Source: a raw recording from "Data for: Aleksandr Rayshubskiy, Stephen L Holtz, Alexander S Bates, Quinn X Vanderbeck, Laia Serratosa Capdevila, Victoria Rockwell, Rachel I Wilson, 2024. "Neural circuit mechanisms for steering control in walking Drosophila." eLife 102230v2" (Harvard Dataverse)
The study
The paper concerns neural circuits that control steering in walking flies. This deposit holds 177 two-photon trials of the central complex, from four experimental and four control flies. From file labels, pump puffs (presumably ATP) were meant to activate P-EN1 neurons carrying the ATP-gated channel P2X2, while E-PG compass neurons were imaged; controls lack the P-EN1 driver. All of this is inferred.

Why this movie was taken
It is one trial of that collection, experimental fly 17, trial 20, not chosen for what it shows. The living fly was probably tethered on a ball; walking is not shown. Top: green is channel 1 (inferred GCaMP6f in E-PG neurons, brighter when calcium rises), magenta is the red detector (source unknown). Bottom: green dF/F of the same field, black-red-yellow-white for 0 to 3.0, relative to each pixel's 20th percentile. 250 frames, 0.2421 s each, cover 60.5 s. Inferred puffs: 8.6, 25.4 and 39.8 s; dose and site unrecorded. Each frame averages 3 volumes of 16 planes (nominal step 4 µm), so depths overlap. Images are spatially smoothed, without motion correction, so brain movement can change dF/F. The neuropil is not named; orientation and pixel size are unknown.

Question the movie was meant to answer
Does the green signal change during the trial, where and when, and does any change relate to the puff times?

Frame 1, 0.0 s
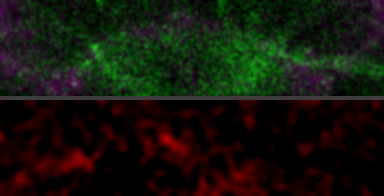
E-PG neurons are the fly's compass cells. In other work, their dendrites tile the ring-shaped ellipsoid body and their axons reach the protocerebral bridge. Local excitation and broad inhibition confine their activity to a "bump" that tracks heading. P-EN1 neurons carry turning signals from the bridge back to the ellipsoid body with an angular offset, so extra activity on one side pushes the bump around. Here, ATP puffs should open P2X2 cation channels in P-EN1 cells, depolarize them and so shift or reshape E-PG activity; the first puff is inferred at 8.6 s.

Before any puff, the E-PG population appears to be in a low-calcium state. Baseline GCaMP fills a broad, diffuse band of neuropil, stronger in one half, with a thin process-like strand running laterally from that side. That resting brightness reflects indicator amount and neurite density as well as calcium, so the brighter half need not be the more active one. In dF/F, only weak, scattered patches rise above baseline, the clearest near the middle of the band and at one flank, all far below the scale's top. They could be modest ongoing compass activity, noise or brain movement; one frame shows no convincing single bump. The neuropil is unnamed, so no heading can be read from it.

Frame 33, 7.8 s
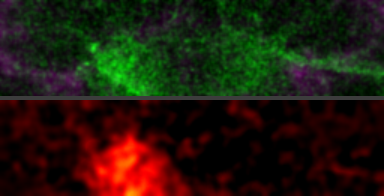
The E-PG population is already active before the first inferred puff at 8.6 s, so P2X2 activation of P-EN1 cells cannot explain these changes if that timing is right. Calcium rises moderately in the half opposite the lateral strand near 1.0 s and is back near baseline by 2.7 s. It then rises in the strand-side half at 4.6 s (dF/F about 1) and spreads toward the middle along the rim farther from the cropped edge, still near 0.9 at 6.8 s. After a weak rise along the cropped edge at 7.3 to 7.5 s, it surges in the opposite half at 7.8 s, the strongest response so far (dF/F roughly 1.5 or more).

Each strong rise occupies one sector while the other stays quiet, as expected from local excitation with broad inhibition. The surrounding red-channel landmarks barely shift, so brain movement is unlikely to be the cause. This is probably a compass bump changing position and strength, perhaps as the fly turns or moves, but walking is unseen and the bump's path between sectors is unresolved. The "low-calcium state" noted earlier was only momentary.

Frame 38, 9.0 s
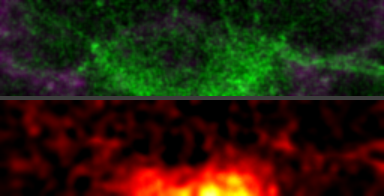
E-PG activity abruptly relocates just after the inferred puff at 8.6 s. Until then the bump holds in the half opposite the lateral strand, peaking near 8.3 to 8.5 s (dF/F about 2) and easing slightly by 8.7 s. At 9.0 s that sector has largely quieted. Calcium is instead high along the cropped edge of the neuropil, from that half across the middle and strongest toward the strand side (dF/F near 3 in places).

A delay of only a few tenths of a second fits ATP depolarizing P-EN1 cells, which would excite offset E-PGs while recurrent inhibition silences the old sector. A spontaneous jump like the earlier ones remains possible. So does tissue displacement by the puff: side landmarks stay roughly in place, but extra thin strands become visible laterally, through either raised calcium or a focus change. Whether the bump slid or jumped is unresolved.

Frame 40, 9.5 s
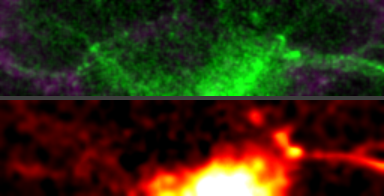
The E-PG population concentrates and strengthens its new activity, about 0.9 s after the inferred puff. The broad band at 9.0 s contracts toward the strand-side half: calcium fades at its far end while the sector from the middle to the strand side climbs stepwise past the top of the scale (dF/F above 3). This clearly exceeds the pre-puff peak of about 2, though the true maximum is clipped and part of the sector lies outside the field.

The gain probably reflects P-EN1 drive added to E-PG recurrent excitation, with inhibition trimming the flank, but a strong spontaneous bump could look similar. The knobs at the strand-side shoulder and the lateral strand brighten in parallel, while the matching knob opposite barely changes in dF/F. They are probably processes of the same active neurons, perhaps E-PG neurites running toward the gall. This steady, one-sided rise favours calcium over a brief puff jolt, although a lasting focus shift could contribute.

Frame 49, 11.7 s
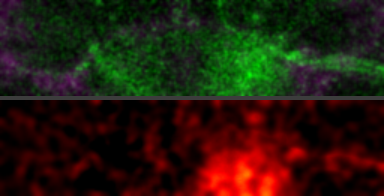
The E-PG population lets its surge subside but keeps the bump on its new side, as a ring attractor could do once an outside push fades. Calcium stays off-scale until 9.7 s, drops to dF/F about 2 by 10.2 s, holds near there until 10.9 s, then eases to roughly 1 to 1.5 by 11.7 s. Activity in the half opposite the strand fades by 10.7 s, leaving one compact strand-side sector, and the old sector does not recover. GCaMP6f typically decays within several hundred milliseconds, so these neurons are probably still firing. Waning P-EN1 drive, as ATP clears, could explain the decline; a spontaneous bump weakening could too.

Between 10.2 and 11.4 s the activity changes from a band along the cropped edge to a broader patch nearer the strand-side shoulder. The bump is probably sliding around the neuropil as it weakens, since the surrounding red landmarks stay in place. The shoulder knobs and lateral strand dim with the surge, consistent with shared activity, and a faint lateral process on the opposite side fades from dF/F too.

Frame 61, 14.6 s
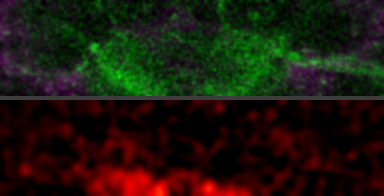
The E-PG population shifts its activity back toward the opposite half about 6 s after the puff, with no further puff inferred, so this fly can relocate its bump without fresh stimulation. That weakens the case that the jump near 9.0 s needed P-EN1 drive, although its unusual size and timing still fit a puff effect.

The strand-side bump first wavers: by 12.1 s it shrinks to a patch along the cropped edge, then rebuilds and moves away from that edge, peaking near 13.3 to 13.6 s (dF/F about 2). By 14.1 s it has fallen to about 0.8, and at 14.3 s it is a small patch back at the cropped edge on the strand side. At 14.6 s calcium is raised along that edge, from the middle into the opposite half (about 1), while the rest of the strand side is near baseline. The bump probably slid along the cropped side of the neuropil, partly outside the field, perhaps as the fly turned, although a jump is not excluded.

The lateral strand brightens with the 13.1 to 13.6 s rise and fades afterward, supporting shared activity. Red landmarks stay nearly fixed, so tissue movement alone is unlikely to explain the switch.

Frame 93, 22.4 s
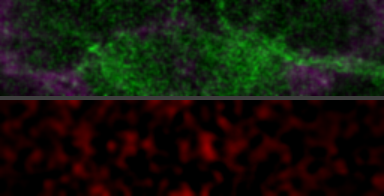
The E-PG population keeps moving its activity between sectors for several seconds, then quiets before the next inferred puff at 25.4 s. By 15.8 s calcium is only modestly raised in the strand-side half (dF/F about 0.7). It appears in the opposite half at 16.5 s, within one frame, and holds there as a compact bump of about 1.2 to 1.4 until 18.2 s while the strand side sits near baseline, as expected from mutual inhibition. Activity lies along the cropped edge from that half toward the middle at 18.5 to 19.4 s and leaves a weak patch near the strand-side edge at 19.7 s. At 20.1 s a weak patch (about 0.7) returns in the opposite half, and by 20.7 s a faint arc (about 0.5) joins both halves along the rim away from the cropped edge. Calcium is barely above scattered background at 21.1 and 22.4 s.

These shifts occur without a puff, so they probably reflect ongoing heading updates. In other work E-PG bumps weaken when flies stop walking, which could explain the quiet, but a bump outside the field would look similar. The curved edge pattern returns at 18.5 s without a puff, so it probably marks activity in the cropped side of the neuropil.

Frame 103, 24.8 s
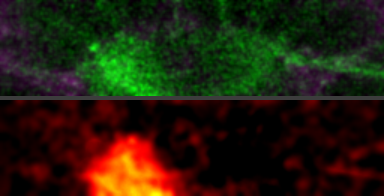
The E-PG population re-forms a strong compass bump about 0.6 s before the second inferred puff, so P-EN1 stimulation cannot explain it unless that timing is wrong. E-PG calcium stays near baseline until about 23.6 s. A faint rise then appears along the cropped edge on the strand side at 24.1 s, and spreads across the middle by 24.3 s (dF/F below 1). At 24.5 s the edge activity is brightest on the opposite side (about 1.6), and by 24.8 s the opposite half holds a compact bump of roughly 1.5 to 2 while the strand side sits at baseline, as mutual inhibition predicts.

The rise within half a second suggests recurrent excitation amplifying a renewed input, perhaps because the fly began walking or turning. The bump probably slid around the cropped side of the neuropil as it grew, partly outside the field.

The lateral strand looks faintly raised while its own side is quiet, and the red landmark beside it dims, so a slight focus shift may contribute there. Such a shift alone is unlikely to create this one-sided surge.

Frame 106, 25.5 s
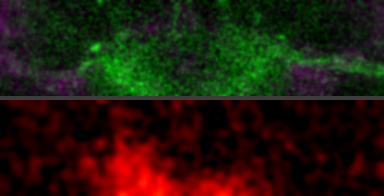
The E-PG population begins to lose its bump in the opposite half around the second inferred puff, and a weaker site of activity appears nearer the middle. Calcium there peaks near 25.0 s (dF/F about 2), narrows by 25.3 s, then falls to about 1 at 25.5 s. By then a second patch, also near 1, lies along the cropped edge from the middle toward the strand side, with a faint hint of it already at 25.3 s.

The decline starts before 25.4 s, so P-EN1 activation probably did not begin it, although ATP could have accelerated the last step. The layout resembles the jump at 9.0 s, but more weakly. Offset P-EN1 excitation with inhibition of the old sector would fit; so would an ordinary heading update, with the old signal decaying as firing drops.

The thin process at the opposite shoulder becomes clearer while its sector dims, and the red landmark beside the strand strengthens, so a small focus shift may contribute.

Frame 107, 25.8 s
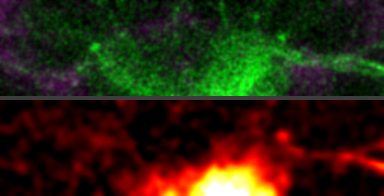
The E-PG population switches its activity to the strand-side half within one frame, about 0.4 s after the second inferred puff. The weak patch near the middle grows from dF/F about 1 to beyond 3 along the cropped edge. The old sector meanwhile falls from about 1 to near baseline, leaving only a moderate shoulder by the middle.

This closely repeats the response at 9.0 s in delay, direction and off-scale size, while the puff-free bumps reached only about 2. The match strengthens the case for P-EN1 drive: ATP probably depolarizes these cells, they excite offset E-PGs, and inhibition silences the old bump. Because both puffs met a bump in the opposite half, a fixed activated site cannot be separated from a fixed angular shift.

The shoulder knob and lateral strand brighten with their sector, as connected neurites would. The red landmarks do not jump at the switch, which argues against a puff jolt as its cause.

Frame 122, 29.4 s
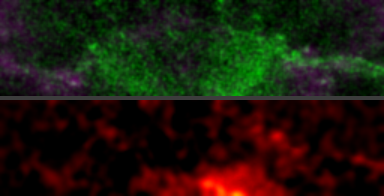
The E-PG population repeats its whole response to the first puff: a brief surge, then a weaker bump held on the same strand side for about 3 s. Calcium peaks near 26.2 s, about 0.8 s after the inferred puff, far off-scale in the neuropil and reaching the top of the scale in both shoulder knobs. It falls to about 2.5 by 27.0 s, holds near 1.5 from 27.7 to 28.7 s, and shrinks to a patch of about 1 along the cropped edge by 29.4 s. The opposite half stays near baseline.

The fast decline probably reflects waning ATP-driven P-EN1 excitation, and the plateau, recurrent E-PG activity under continued inhibition of other sectors.

As after the first puff, the activity changes about 2 s after the puff from a band along the cropped edge to a compact patch nearer the strand-side shoulder, then returns to the edge at 29.2 s. The landmarks stay nearly fixed, so this is probably the bump drifting around the neuropil, perhaps with turning, rather than tissue moving and relaxing.

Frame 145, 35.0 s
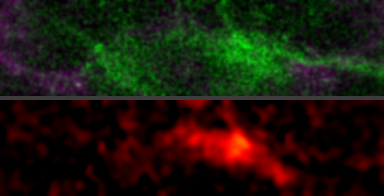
The E-PG population lets the post-puff bump die away, then builds a new one about 10 s after the second puff and well before the third. Calcium along the cropped strand-side edge falls below dF/F 1 by 30.4 s, then becomes weak and diffuse. It recovers briefly to about 1 within that half at 32.1 s, and is near baseline at 33.0 and 34.0 s. By 35.0 s a curved band runs from the middle to the strand-side shoulder, peaking near 1.4, while the opposite half stays quiet.

This return without a puff probably reflects recurrent excitation amplifying renewed walking or turning input. It also shows that strand-side activity alone is not a puff signature; the off-scale size and short delay are more distinctive.

The new band lies along the rim away from the cropped edge, not along the cropped edge where the puff surges began. The bump therefore occupies a different sector of the same side, probably a different heading. Landmarks shift slightly sideways from 34.7 to 35.2 s, so movement, perhaps from the fly's own behaviour, may shape the band a little.

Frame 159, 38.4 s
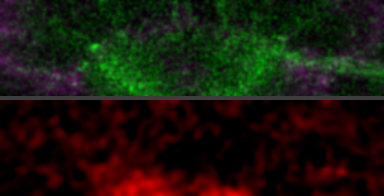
The E-PG population holds its strand-side bump unsteadily for about 3 s, then moves its activity toward the opposite half before the third inferred puff at 39.8 s. Calcium stays near dF/F 1.4 at 35.5 s, sags to roughly 0.5 at 36.2 and 36.7 s, and recovers to about 1.1 in much the same sector by 37.2 s. That recovery suggests recurrent excitation, or a persistent input, preserves the position while strength varies, perhaps with walking.

Between 37.9 and 38.4 s that sector falls near baseline, and calcium rises to about 1 along the cropped edge, from the opposite half past the middle. This resembles the puff-free switch at 14.6 s, so it probably reflects a heading update through neuropil partly outside the field.

The opposite knob brightens too, but a faint lateral process appears beside it while the lateral strand dims. A small tissue or focus shift may therefore exaggerate the change, and such shifts evidently need no puff.

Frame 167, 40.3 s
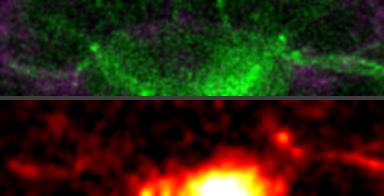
The E-PG population switches sectors after a puff for the third time. Beforehand it consolidates the edge activity into a compact bump in the opposite half, reaching dF/F about 1.5 to 2 by 39.1 s and slightly above 2 at 39.4 to 39.6 s, while the strand side stays at baseline. This bump is not declining before the puff at 39.8 s, unlike the second. By 40.1 s its sector has dropped below 1 and two foci near 1.5 to 2 flank the middle along the cropped edge; by 40.3 s the strand-side focus exceeds 3.

Three matching delays, directions and off-scale sizes make chance unlikely and favour P-EN1 drive with recurrent inhibition. The start is again in the opposite half, so fixed site and fixed shift remain inseparable here. Paired foci could be a bump handover, or fast movement averaged within one frame.

Lateral processes brighten on both sides, even beside the quieting sector, perhaps because their neurites belong to E-PGs active along the cropped edge. The landmarks drift sideways near 39 s but are back in place by the surge, so displacement is an unlikely cause of it.

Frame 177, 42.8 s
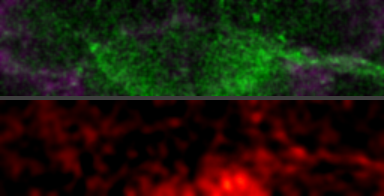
The E-PG population completes its third surge and then weakens without leaving the strand-side half. Calcium there stays far off-scale at 40.8 s, is still off-scale over a smaller area toward the middle at 41.1 s, and drops to dF/F about 2 by 41.5 s. It hovers near 1.5 to 42.3 s and is about 1 at 42.8 s, while the opposite half stays near baseline. The shoulder knobs, which are not clipped, peak near 40.8 s, about 1 s after the puff, close to the second response's timing.

The quick fall probably reflects fading ATP-driven P-EN1 excitation plus GCaMP decay. The remaining bump suggests recurrent E-PG excitation with continued inhibition elsewhere, though it reaches about 1 somewhat sooner than after the second puff.

The long band along the cropped edge shrinks to a smaller patch on the strand side by 42.0 s, and the opposite lateral process fades with it. The landmarks stay put, so this is probably the active sector narrowing rather than tissue relaxing.

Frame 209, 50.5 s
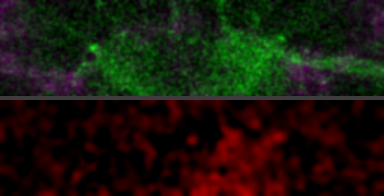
The E-PG population hands its post-puff bump back to the opposite half almost at once, then swings weakly between the halves without another inferred puff. Calcium crosses the middle along the cropped edge at 43.0 s and fills the opposite half near its edge at 43.3 to 43.5 s (dF/F about 1.1 to 1.4) while the strand side falls to about 0.2. It is back at the strand-side edge at 44.2 s (about 1), weakly opposite at 44.7 s, and at background by 45.4 s. A second swing reaches the opposite half at 46.0 s (about 0.9) and the strand-side edge at 46.5 to 47.0 s (about 0.8). A weaker patch occupies the opposite half from 47.9 s, and at 50.5 s a broad strand-side patch remains (about 0.5 to 0.7).

One half usually dominates at a time, so inhibition probably continues to confine activity while the drive falls. The repeated passage along the cropped edge suggests a bump rocking back and forth over that side, probably as heading updates, perhaps while the fly walks little.

The surrounding landmarks stay nearly fixed, which argues against displacement as the main cause. The lack of any off-scale surge here fits the earlier surges being puff-linked.

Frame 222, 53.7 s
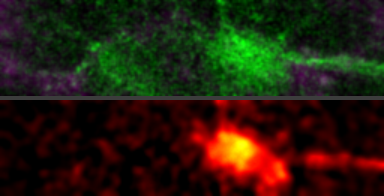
The E-PG population falls silent, then rebuilds a strong strand-side bump in bursts, about 14 s after the last inferred puff. The weak patch shrinks by 51.0 s, and calcium is indistinguishable from background at 51.5 and 52.0 s. It reaches dF/F about 1 at 52.7 s, sags to roughly 0.5 at 53.2 s, and surges to about 2 at 53.7 s, while the opposite half stays quiet.

The second rise returns to nearly the same sector, so the position probably persists while drive varies, perhaps with bouts of walking or turning. This sector lies toward the rim away from the cropped edge, clear of the place where the puff surges began. Recurrent excitation with inhibition elsewhere could amplify such input quickly. This bump matches the earlier puff-free ceiling of about 2, supporting off-scale size as the puffs' distinctive feature.

The lateral strand rises with the surge, to about 1, while landmarks barely shift, so displacement is an unlikely main cause. The strand hardly rose with the weak patch at 50.5 s, so it may follow only stronger bumps or particular E-PG neurites.

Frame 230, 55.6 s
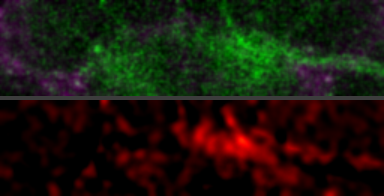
The E-PG population holds its strand-side bump for about 1.2 s and then lets it fade, without a puff. Calcium eases from dF/F about 2 to 1.2 by 54.4 s, recovers to about 1.7 in the same sector by 54.9 s, then falls to about 1.1 at 55.4 s and mostly below 1 at 55.6 s. Recurrent excitation probably keeps the position while the drive fluctuates, perhaps with walking. The last drop is fast enough to suggest that firing fell sharply, leaving GCaMP to decay.

A smaller focus toward the strand-side edge rises and falls with the main patch, as expected if both belong to one bump. The opposite half shows only faint speckle at the end, too weak to call a handover.

This hold resembles the post-puff plateaus, so persistence alone does not mark a puff. The fading patch becomes a narrow band as a thin process above it tilts, so slight tissue movement probably alters its final shape.

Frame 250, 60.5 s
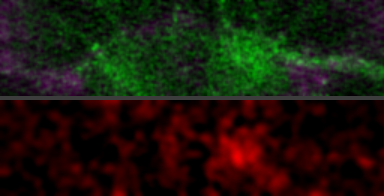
The E-PG population fires one more strong strand-side bump, about 18 s after the last inferred puff, then quiets as the trial ends. Calcium stays near dF/F 1 at 56.4 s, sags to about 0.6 at 57.3 s, surges slightly above 2 by 58.1 s, and is about 1.6 at 58.8 s, with a second focus strengthening at the strand-side flank. From 59.0 to 59.5 s the fading activity stretches along the rim away from the cropped edge toward the middle (about 1), and at 60.0 to 60.3 s a weak patch (about 0.6) lies in the opposite half. A strand-side patch below 1 returns at 60.5 s. The late shift is faint, but could be the bump drifting around that rim.

The rebuilt bump returns to nearly the same sector, suggesting a preserved position under fluctuating drive, perhaps walking bouts. The lateral strand and the thin process above the bump brighten with the surge while landmarks barely move, supporting calcium and a strand that follows stronger bumps.

E-PG activity therefore changes throughout, but only the three puffs precede off-scale surges, each within about 0.5 s. The landmarks hold still during those surges, so tissue displacement is an unlikely cause. That favours P-EN1 drive, although matched controls are needed.

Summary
E-PG neurons are compass cells whose bump of activity, in other work, is sustained by local excitation and broad inhibition. P-EN input arrives with an angular offset and excites E-PGs (PMC5440168), so it can push the bump. Here one half of the imaged neuropil usually dominated, and activity moved repeatedly between halves, often sliding along the cropped edge, with strong puff-free bumps reaching dF/F of about 2.

After each inferred puff (8.6, 25.4 and 39.8 s), E-PG activity left the half opposite the lateral strand and surged off-scale along the cropped edge on the strand side within about 0.5 s. It remained high for about a second, then fell to a weaker bump that lasted seconds and, after the first two puffs, drifted toward the strand-side shoulder. ATP-driven P-EN1 excitation, E-PG recurrence and inhibition of the old sector would explain this sequence.

Activity returned to the opposite half without a puff (14.6, 16.5, 24.8, 38.4, 43.3 and 46.0 s). After near-silence at 51.5 to 52.0 s, strand-side bumps rebuilt at 53.7 and 58.1 s, nearer the rim away from the cropped edge. Fluctuating walking or turning input probably drove these changes, but walking was not seen.

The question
The movie answers partly. E-PG GCaMP signal clearly changes throughout, in both halves and often along the cropped edge. Many changes precede puffs or occur far from them (7.8, 14.6, 24.8, 43.3, 53.7 and 58.1 s). The puff-related response is the repeated switch to an off-scale strand-side surge, seen at 9.0 to 9.7, 25.8 to 26.2 and 40.3 to 41.1 s.

Three similar responses make a link to the puffs likely. Tissue displacement is an unlikely cause, because the red landmarks shift only briefly, mostly away from puffs, and are back in place during the surges. In three other experimental trials (two flies), E-PG activity also changed after puffs more than at random times and took up a consistent position. In two control trials without the P-EN1 driver it did neither, although single bumps sometimes followed a puff. This favours P-EN1 drive without proving it: puff times are inferred, the bump is partly outside the field, and few controls were compared.

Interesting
First, a bump in the opposite half occupied about 6% of the trial, yet it was present just before all three puffs. Chance is therefore unlikely; puffs may have been timed by bump position or by behaviour. This trial alone cannot separate a fixed activated site from a fixed shift. In another fly, puffs delivered when E-PG activity was quiet or weak still evoked a surge at one site, which favours a fixed site. My confidence is moderate. Puffs at randomized bump positions, imaged across the whole structure, would test this.

Second, strand-side bumps rebuilt in nearly the same sector after near-silence (51.5 to 58.1 s). Heading information might persist while activity is low, perhaps through landmarks or self-motion input. My confidence is low to moderate, since a bump could hide outside the field. Whole-structure imaging with ball tracking in darkness would help.

Third, the lateral strand brightened with strand-side bumps, mainly stronger ones, and hardly with bumps in the opposite half, whose own shoulder knob rose instead. Calcium may report particular E-PG neurites belonging to each side. My confidence is moderate for the pairing and low for the anatomy, because dF/F also follows focus shifts. Sparse labelling, a calcium-insensitive reference dye and motion-corrected volumes could distinguish these explanations.

